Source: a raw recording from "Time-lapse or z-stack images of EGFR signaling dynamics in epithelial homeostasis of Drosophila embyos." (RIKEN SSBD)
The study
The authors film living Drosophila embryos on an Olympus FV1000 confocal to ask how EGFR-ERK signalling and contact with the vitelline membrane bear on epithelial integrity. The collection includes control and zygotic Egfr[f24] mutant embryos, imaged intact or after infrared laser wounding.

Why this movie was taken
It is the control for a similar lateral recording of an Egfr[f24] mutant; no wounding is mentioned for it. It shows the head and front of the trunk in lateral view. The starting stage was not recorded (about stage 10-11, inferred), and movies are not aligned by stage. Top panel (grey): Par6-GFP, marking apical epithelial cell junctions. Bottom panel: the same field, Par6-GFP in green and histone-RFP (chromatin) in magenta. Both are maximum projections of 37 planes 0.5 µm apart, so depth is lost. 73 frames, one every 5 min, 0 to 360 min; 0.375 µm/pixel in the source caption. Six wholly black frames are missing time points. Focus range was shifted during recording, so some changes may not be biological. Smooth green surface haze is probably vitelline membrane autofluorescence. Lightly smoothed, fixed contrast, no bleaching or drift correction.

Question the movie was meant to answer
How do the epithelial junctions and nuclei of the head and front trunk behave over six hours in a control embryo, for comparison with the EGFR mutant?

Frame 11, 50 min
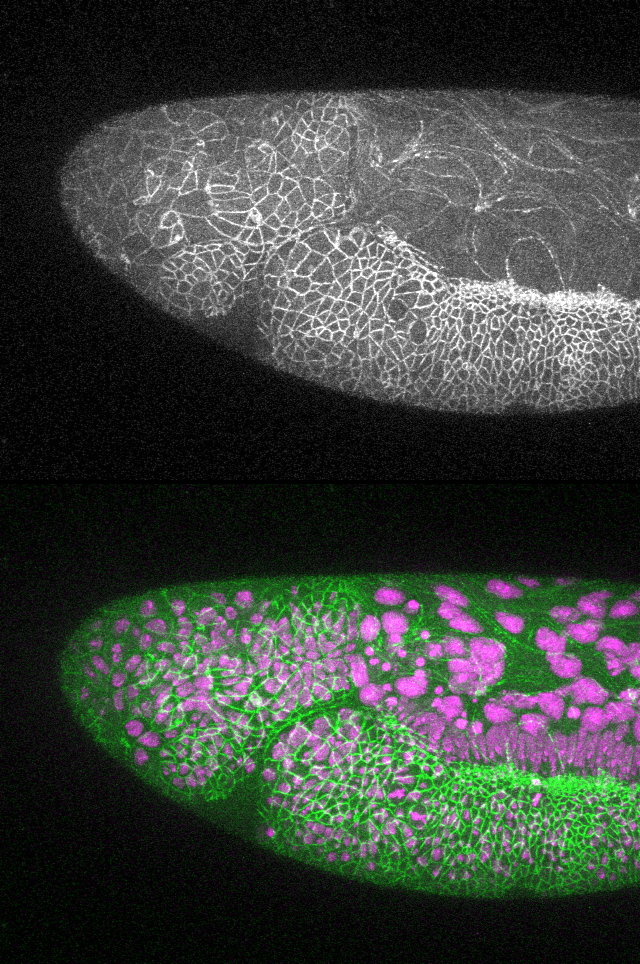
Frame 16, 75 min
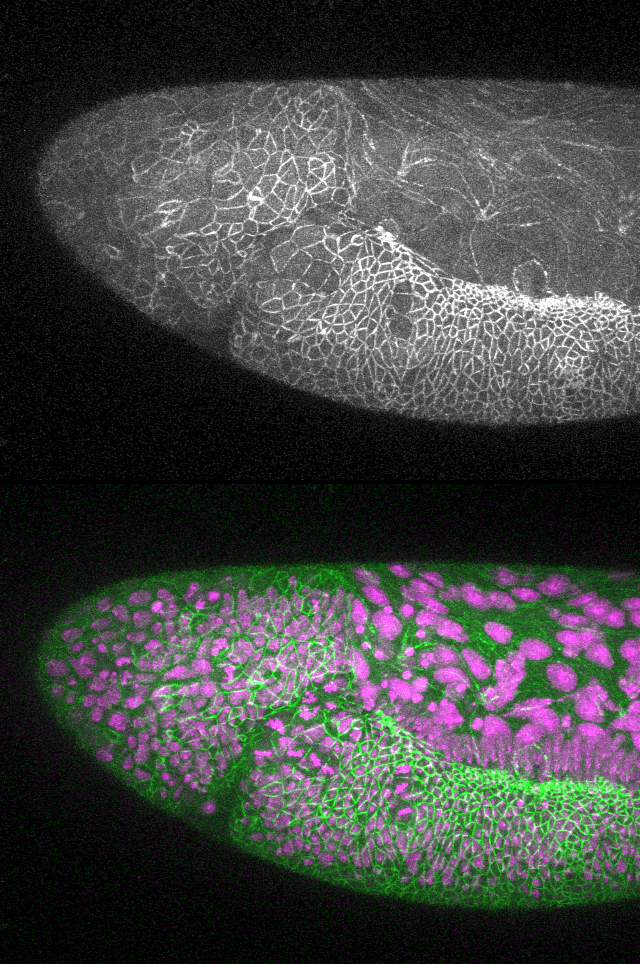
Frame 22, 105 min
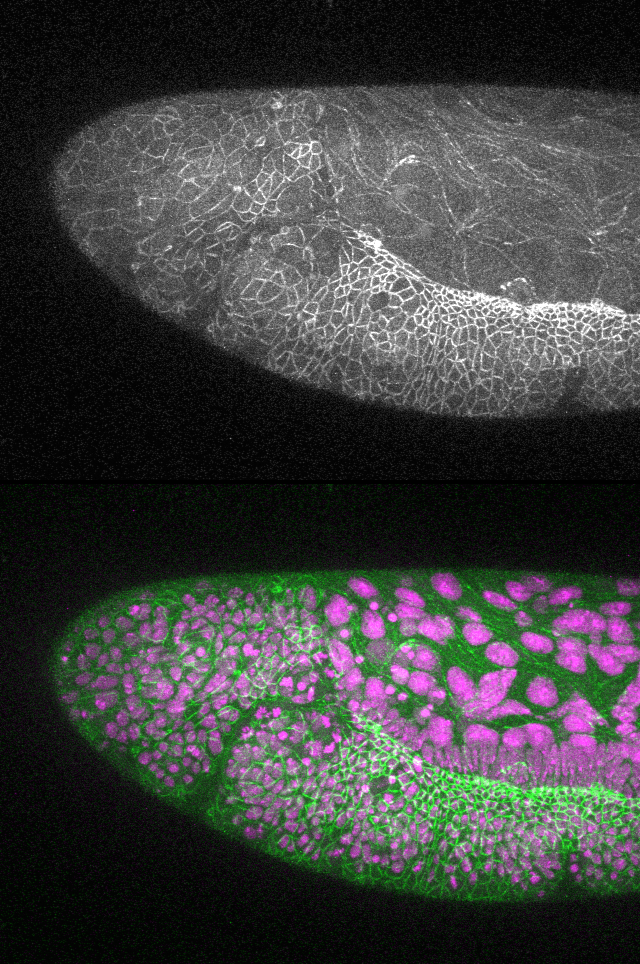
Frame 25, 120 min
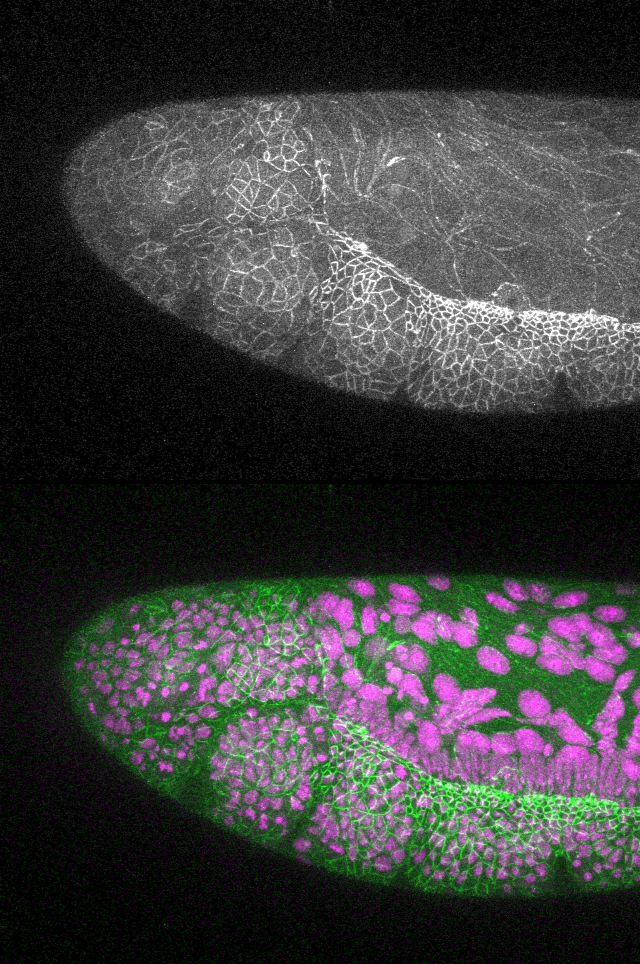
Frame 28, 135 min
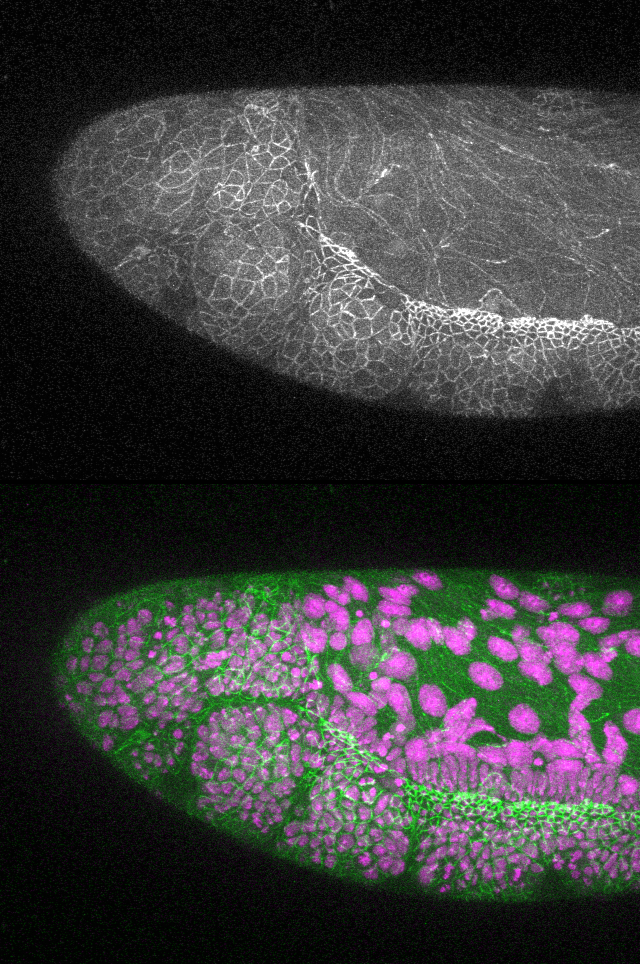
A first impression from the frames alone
One small Par6-poor window holds mitotic figures for about an hour. Seen: a dark window in an otherwise closed mesh contains condensed bars or paired masses at 50, 60, 70, 75, 80, 100, 105 and 110 min, while most cells around it are in interphase. Established: one embryonic mitosis lasts far less than an hour. Inference: either neighbours divide in relay at one site, so the window passes from cell to cell, or a precursor divides repeatedly, for example a neural or sensory lineage just below the surface. This recurrence differs from the more synchronous domain just behind the furrow.

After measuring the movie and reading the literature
Neighbouring cells in one patch divide in turn
In one small patch of skin behind the head of a single fly embryo, dividing cells are visible for over an hour because at least four, and probably six, neighbouring cells divide in overlapping turns rather than one cell dividing again and again.

What could not be tested comes first. There is one control embryo, no depth, no lineage or fate marker, and 40, 45, 55 and 90 min are missing. One of six figures, E, could not be traced back even when re-examined.

Behind the head furrow, a dark opening in the Par6 mesh contains condensed chromatin in all 12 available frames from 50 to 115 min. It consists of rounded dividing cells, each darker in GFP than 90-100% of nearby cell interiors, with thin junctions still visible between them. Two tiles covering the patch hold 14 and 13 detected figures over this time; the other 18 tiles hold 0-9. These are figure counts per frame, so a lasting plate counts repeatedly.

At 65 min four condensed figures coexist, so at least four cells take part. Of six followed figures, five are succeeded directly by a separating pair and the sixth, C, probably so after a missing frame: A by 70 min, B by 80, C by 95, D by 105, E by 115, F by 135. Paired masses lie 8.6-12.6 um apart in projection. A relay among neighbours therefore explains the window. A single arrested metaphase, or one precursor dividing repeatedly, does not. E could still be a second-round daughter. What orders the divisions is untested.

The claim that this patch differs from the one by the furrow fails. Plates have a bright figure nearby five minutes later in 21/28 cases in the window and 30/45 behind the furrow. Early frames already gave 7/8 in the window, so the episode has no sharp onset.

By hand linking, five of six figures seem to last about 15-25 min, longer than the roughly 4.5 min metaphase reported for cycle 14 (PMC11165716), which is an earlier cycle. Ventral plates persisted in 2/9 cases and head plates in 21/46, but the counts are few, non-independent and affected by viewing angle. Matching at long lags still found followers in the window, up to 7/15, so neighbours contaminate this measure. Maximum projection can also merge or swap adjacent figures. Light can prolong mitosis in human cells, yet persistence does not rise steadily here. The duration is a weak lead.

Drift and repeated frames do not explain the window. The mutant movie showed only a brief cluster before collapse: 0 of 1 repeats, not a fair test.

The nearest opened paper is the source, PMC10108703, which reports clustered epithelial mitosis in fixed heads. What remains new is the order of division in one patch of one embryo: an ordinary mitotic patch.

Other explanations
1) One precursor dividing repeatedly. Against: four simultaneous figures; pairs 8.6-12.6 um apart in projection. For: E appears 25-35 min after A and B split and was not traced back, so one second-round division is possible. Neural or sensory markers and depth are missing. As main cause 0.03; for E alone about 0.2.
2) One arrested metaphase. Against: 5 of 6 figures give a pair directly. 0.02.
3) Apoptosis or extrusion. Against: bars, then pairs, then interphase nuclei and a closed mesh by f25-26. 0.02.
4) Focus, projection or bleaching. Against: adjacent mesh in focus, discs coincide with chromatin that changes shape and separates. 0.02 for the window; projection could still merge or swap neighbouring figures in single links.
5) Light-induced slowing of mitosis as cause of the long plates. For: repeated two-channel stacks; light prolongs mitosis in human cells (PMC10620154); early plates looked brief. Against: persistence does not keep rising (7/31, 20/43, 8/42, 6/63 through the movie). 0.25.
6) Chance matching or hand-link swaps making plates look longer. For: at lags of 25-45 min, when the same plate should be gone, the window still gives matches (2/11, 3/15, 7/15 at f13-18). Against: the dark disc is followed with the plate for B and D. 0.3 for duration, not for the relay.

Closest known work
Nearest: PMC10108703 (opened, passages and Methods). Same: clustered planar epithelial mitosis in control embryos of this study. Differs: fixed, head, no succession. Left as new: only the cell-by-cell order in one post-furrow patch of one embryo.
PMC11165716 (opened, passages): cycle 14 ectoderm, metaphase start -7 and anaphase -2.5 min, about 4.5 min. Differs: earlier cycle, ventral view; not a matched standard.
PMC7132200 (opened, passages): wing-disc cells lose E-cadherin and Armadillo when rounding and regain them. Same: weak junction signal at mitosis. Differs: tissue and marker.
PMC10620154 (opened, passages): illumination prolongs mitosis in human RPE1 cells. Differs: system.
PMC3789813 and PMC12951602 (opened, passages): background on cycle 16 exit and ectoderm divisions; nothing on relay timing found.
PMC4696517 (opened by keyword): no match for prolonged mitosis.
Foe 1989 mitotic domains and asynchronous cycle 15/16: recalled, not opened.

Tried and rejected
Tests needed and not possible here: 3D tracking at higher frame rate, lineage, neural or sensory markers, a second control embryo.
Test run and failed: tracing E back, unresolved.
Automatic linker: tracks up to 85 min by jumping between figures; durations discarded.
Progressive slowing by light dose: suggested by brief plates in early frames, not supported later.
Control at 25 min lag: strict plate matching gave 0/22, 1/37, 1/42, 4/59; the looser matching used for regional comparison gave in the window 1/4, 2/11, 1/13 at 25 min and up to 7/15 at 45 min at f13-18, and behind the furrow 7/24 (f13-18) and 2/18. The looser measure is therefore contaminated by neighbours.
Earlier contrast of 13/15 window against 7/21 ventral mixed time periods; replaced by the same-period counts.
Early window frames (f1-8) also gave 7/8 matches, so mitotic-like figures were present there before the reported start; the hour is not a sharp onset.
The reader's contrast with a synchronous domain behind the furrow is rejected: 20/27 (f13-18) and 10/18 (f20-28) plates there also have a follower.

